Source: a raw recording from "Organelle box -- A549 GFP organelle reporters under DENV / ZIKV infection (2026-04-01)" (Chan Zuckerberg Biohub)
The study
Live human lung adenocarcinoma cells (A549), each well carrying one GFP-tagged organelle marker (SEC61B, TOMM20, EEA1 or CLTA), were filmed in 3D every 6 h on a spinning-disk confocal in wells that were uninfected or given dengue or Zika virus, two wells each.

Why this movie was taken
It is one field of 18 from the dengue wells with the CLTA marker (this one is well D4), part of a systematic collection and not chosen for what it shows. Left: GFP-CLTA, a marker for clathrin-coated vesicles, as a maximum projection that may not span the whole cell depth, shown with gamma 0.7; the brightest parts can saturate. Right: label-free phase, one plane. No channel reports which cells are infected. Three frames, at 0, 6 and 12 h after the first; filming began a few hours after virus was added, dose not given. Later frames had no cells in focus and were cut. Scale 0.352 µm per pixel. Cells can move, divide or detach unseen between frames; bleaching, drift and focus are not corrected. Uninfected and Zika fields share the layout and contrast.

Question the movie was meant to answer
Do the clathrin marker's distribution and the cells' shape or number change over 12 h in a dengue-infected well, and if so, how?

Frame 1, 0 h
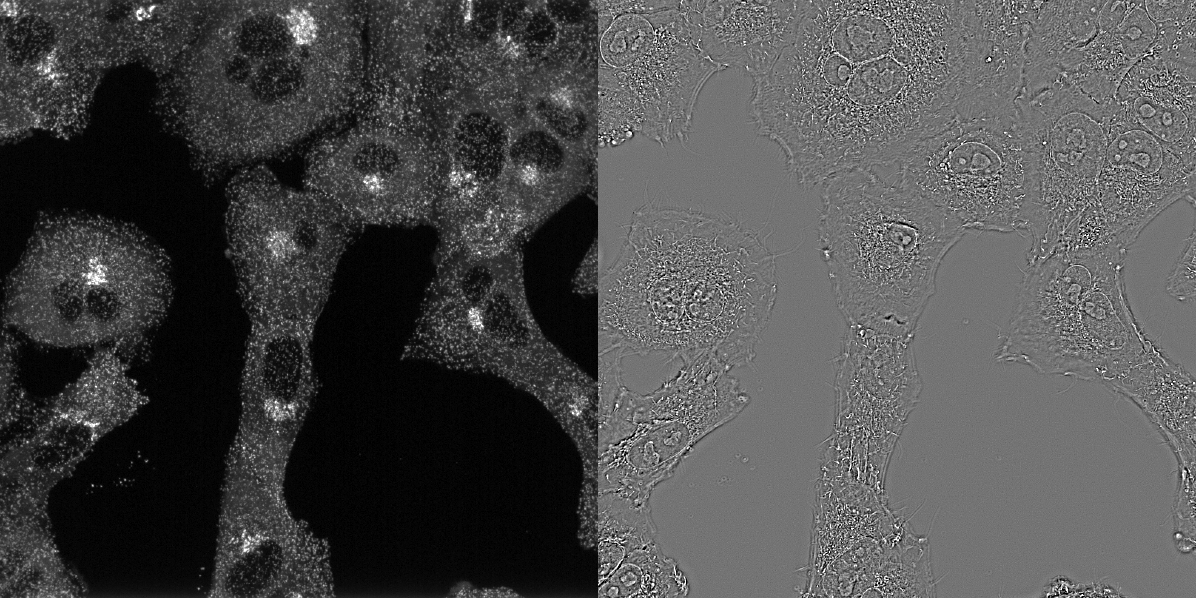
These A549 cells are running clathrin traffic at two main sites. Clathrin light chain A (CLTA) is part of the coat that shapes vesicles: at the plasma membrane, coated pits take in receptors and cargo, while coats at the trans-Golgi network and endosomes sort cargo between compartments. Both pools seem present here: fine GFP-CLTA puncta cover each cell out to its margins, and most cells have a dense cluster beside the nucleus, probably trans-Golgi and nearby endosomes. The haze between puncta probably includes unassembled cytosolic clathrin. Puncta overlying the dark nuclei likely sit on membrane above or below them, brought together by the projection.

Dengue virus can enter through pre-existing clathrin-coated pits (PMC2592694), though the route varies with virus and host: blocking the clathrin route in A549 cells raised, not lowered, the yield of a dengue-3 strain (PMC4607419). Replication then uses remodelled ER membranes. Filming began hours after virus was added, so much of the first entry may already be over; the test is whether later infection alters clathrin organization, cell shape or survival.

For now the cells look healthy: flat, spread and joined in patches around open substrate, with intact nuclei and clear nucleoli. One very large cell holds three nuclei, and at least two others, the disc-shaped cell and a triangular one, each hold a pair beside one shared cluster; A549 cultures can contain such cells without infection. Puncta left on bare substrate are probably membrane shed by a moving cell. Nothing identifies which cells are infected.

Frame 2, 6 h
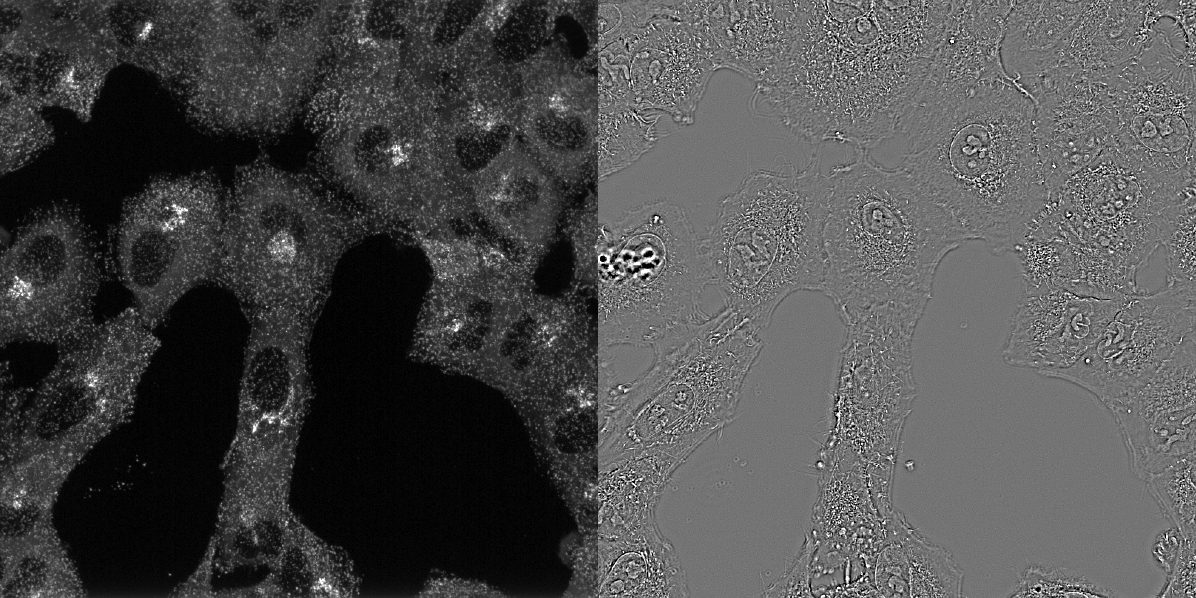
The cells keep moving and spreading while clathrin traffic holds its pattern: cell cover rises from about 59 to 65% of the field, puncta still reach the margins at nearly the same density, and most cells keep a bright cluster beside the nucleus. Six more hours in the dengue well have therefore not visibly dispersed the presumed trans-Golgi pool or cleared coats from the surface.

Cell division has probably added cells. The triangular cell that held two unequal nuclei around one cluster is replaced by two neighbours with facing, folded nuclei and a clathrin cluster on each outer side, the mirror arrangement daughters often show as each organizes its own Golgi region. Where the disc-shaped cell held two small nuclei, two cells also lie side by side, each with one larger nucleus and its own cluster. That cell was flat and showed no furrow at 0 h, so either it divided in between or a neighbour crawled in. The right-hand one now meets the central cell. The very large multinucleate cell has drawn back from the gap, its margin by roughly 10–15 µm, while the puncta on bare substrate kept their arrangement, as shed membrane should.

Strongly refractile round bodies now overlie one left-hand cell. They are probably fragments of a dying cell, or else vacuoles; its clathrin pattern looks intact, and similar bodies sit over cells in an uninfected well, so they do not mark infection.

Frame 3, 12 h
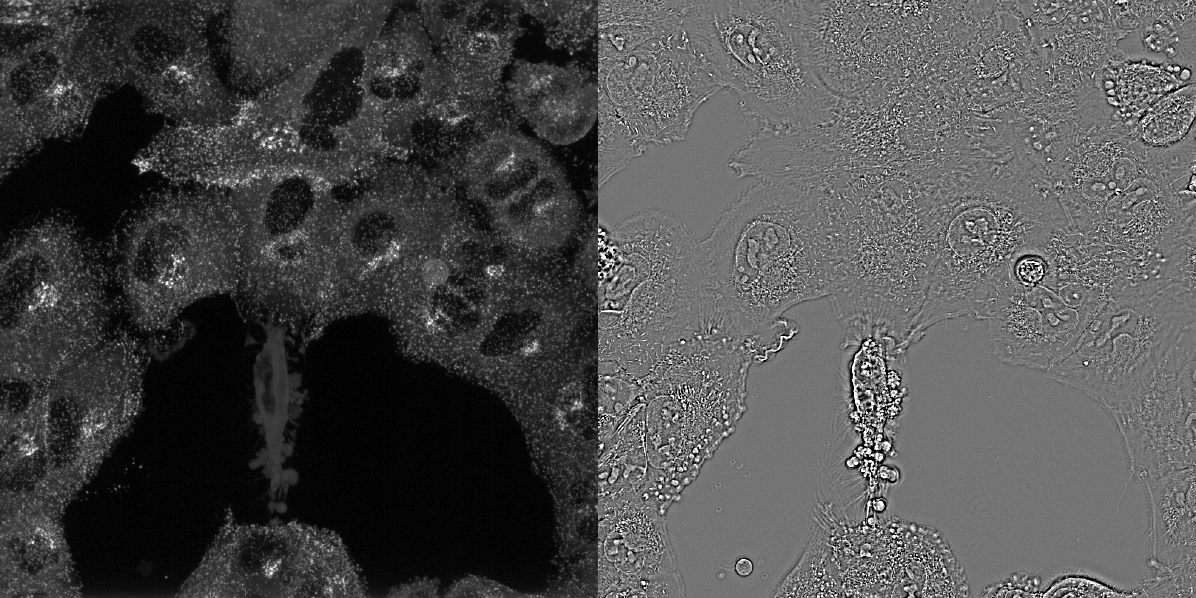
One cell has collapsed and is probably dying: the cell that lay between the two lower gaps has shrunk to a narrow, blebbing strand with thin retraction fibres. Its GFP-CLTA puncta have almost gone, about 1 per 100 µm² against 16 at 6 h, and the juxtanuclear cluster with them, so its coats have probably disassembled. The remaining diffuse signal is no brighter although the cell shrank, so protein may also have leaked out. Blebbing suggests apoptosis; secondary necrosis is possible.

Rounding or blebbing alone does not do this. Near the upper right edge two cells pressed together along a straight face have rounded up, one ringed by blebs, yet keep puncta and clusters; they may be finishing division or starting to die. Just below, two elongated nuclei lie parallel with a clathrin-lined boundary between them and clusters on their outer sides, probably new daughters of the single cell seen there at 6 h. A small round body with diffuse GFP nearby may be a dead-cell fragment, and beaded margins on lower cells may be blebs or retraction.

Most neighbours remain attached and keep both clathrin pools, and cell cover reaches about 70%. The multinucleate cell has withdrawn further, and another has extended across the upper gap, its puncta dense along its edge, perhaps where membrane folds or overlaps the central cell. In that central cell, clathrin rings a dark oval beside the nucleus, possibly a vacuole or nuclear lobe.

Near-complete clathrin loss thus accompanies one cell's collapse, not a field-wide change. Retracted cells with sparse, dim puncta also appear in an uninfected well, so dengue need not be the cause; light stress or background death could do it.

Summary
These A549 cells keep clathrin working at two sites: pits at the plasma membrane, which take in cargo, and a cluster beside the nucleus, probably trans-Golgi and endosomes, which sorts it. At 0 h GFP-CLTA marks both pools in most of the flat, spread cells. At 6 h both pools persist while the cells move and probably divide: where a triangular cell held two nuclei beside one cluster, two cells now mirror each other with a cluster apiece, and the disc-shaped binucleate cell is likewise replaced by two, by division or by a neighbour's arrival. The large trinucleate cell draws back from the gap. Refractile bodies overlie one left-hand cell, whose clathrin pattern looks intact.

By 12 h the cell between the two lower gaps has collapsed into a blebbing strand and is probably dying. Its GFP-CLTA is diffuse, almost without puncta and with no cluster, so its coats have probably come apart. Two other cells have rounded up, one blebbing, yet keep their clathrin pattern, and another pair looks newly divided. Most neighbours stay attached, some spreading further, and still organize clathrin normally. Active traffic is inferred from this pattern, since 6 h intervals cannot show vesicles moving.

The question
The movie answers this partly. Across the field, clathrin distribution barely changes: all three frames show surface puncta and juxtanuclear clusters in most cells. Detected puncta fall slightly, from about 15 to 13 per 100 µm², and two uninfected fields fall from about 15 to 14 and 14 to 12, so bleaching, focus or crowding may explain it. Cells cover more of the substrate, 59, 65 and 70% of the field, and segmented juxtanuclear clusters rise from about 17–20 to 21–29, so cell number probably grew or cells moved in; the exact net number is uncertain because cells cross the edges, overlap and divide or detach unseen. Uninfected fields also fill in (73 to 79% and 49 to 71%), as does a Zika field (79 to 94%). Shape changes through migration, division and rounding, and drastically in the one cell that collapses. Refractile bodies, rounding with blebs, and retracted cells with sparse, dim puncta also occur in an uninfected well, though none checked there was as empty of puncta as the collapsed strand. No channel identifies infection, so nothing here can be assigned to dengue. Later times might differ: in other work A549 cells all infected with dengue-2 looked like mock cells even at 28 h (PMC3966871).

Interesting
First, a fixed pattern of clathrin puncta persists on bare substrate in all three frames. Coats in living cells usually turn over within minutes, so these may be shed membrane lacking uncoating machinery. In other cells retraction fibres break off as footprints, but those carried little of the clathrin adaptor AP2 (PMC10920918), so torn-off clathrin-bearing adhesions are an alternative. I am confident they persist, less so of their origin. Frequent imaging with a membrane dye and photobleaching would test exchange.

Second, the cell that collapses still had clathrin puncta and a cluster at 6 h, so gross coat loss came later, perhaps with death itself. Rounded, blebbing neighbours at 12 h keep their puncta, which suggests that coat loss needs more than a change of shape, perhaps energy failure or membrane rupture. The loss is clear; its order and cause are not. Imaging every few minutes with caspase and membrane-integrity reporters, then staining for viral antigen, would order the events.

Third, at 12 h puncta crowd the edge of the cell extending across the upper gap. They could be long-lived clathrin plaques, which depend on integrin αvβ5 in other cells (PMC6148028), or simply folded or overlapping membrane. Confidence in plaques is low; TIRF imaging with AP2 and αvβ5 would tell.

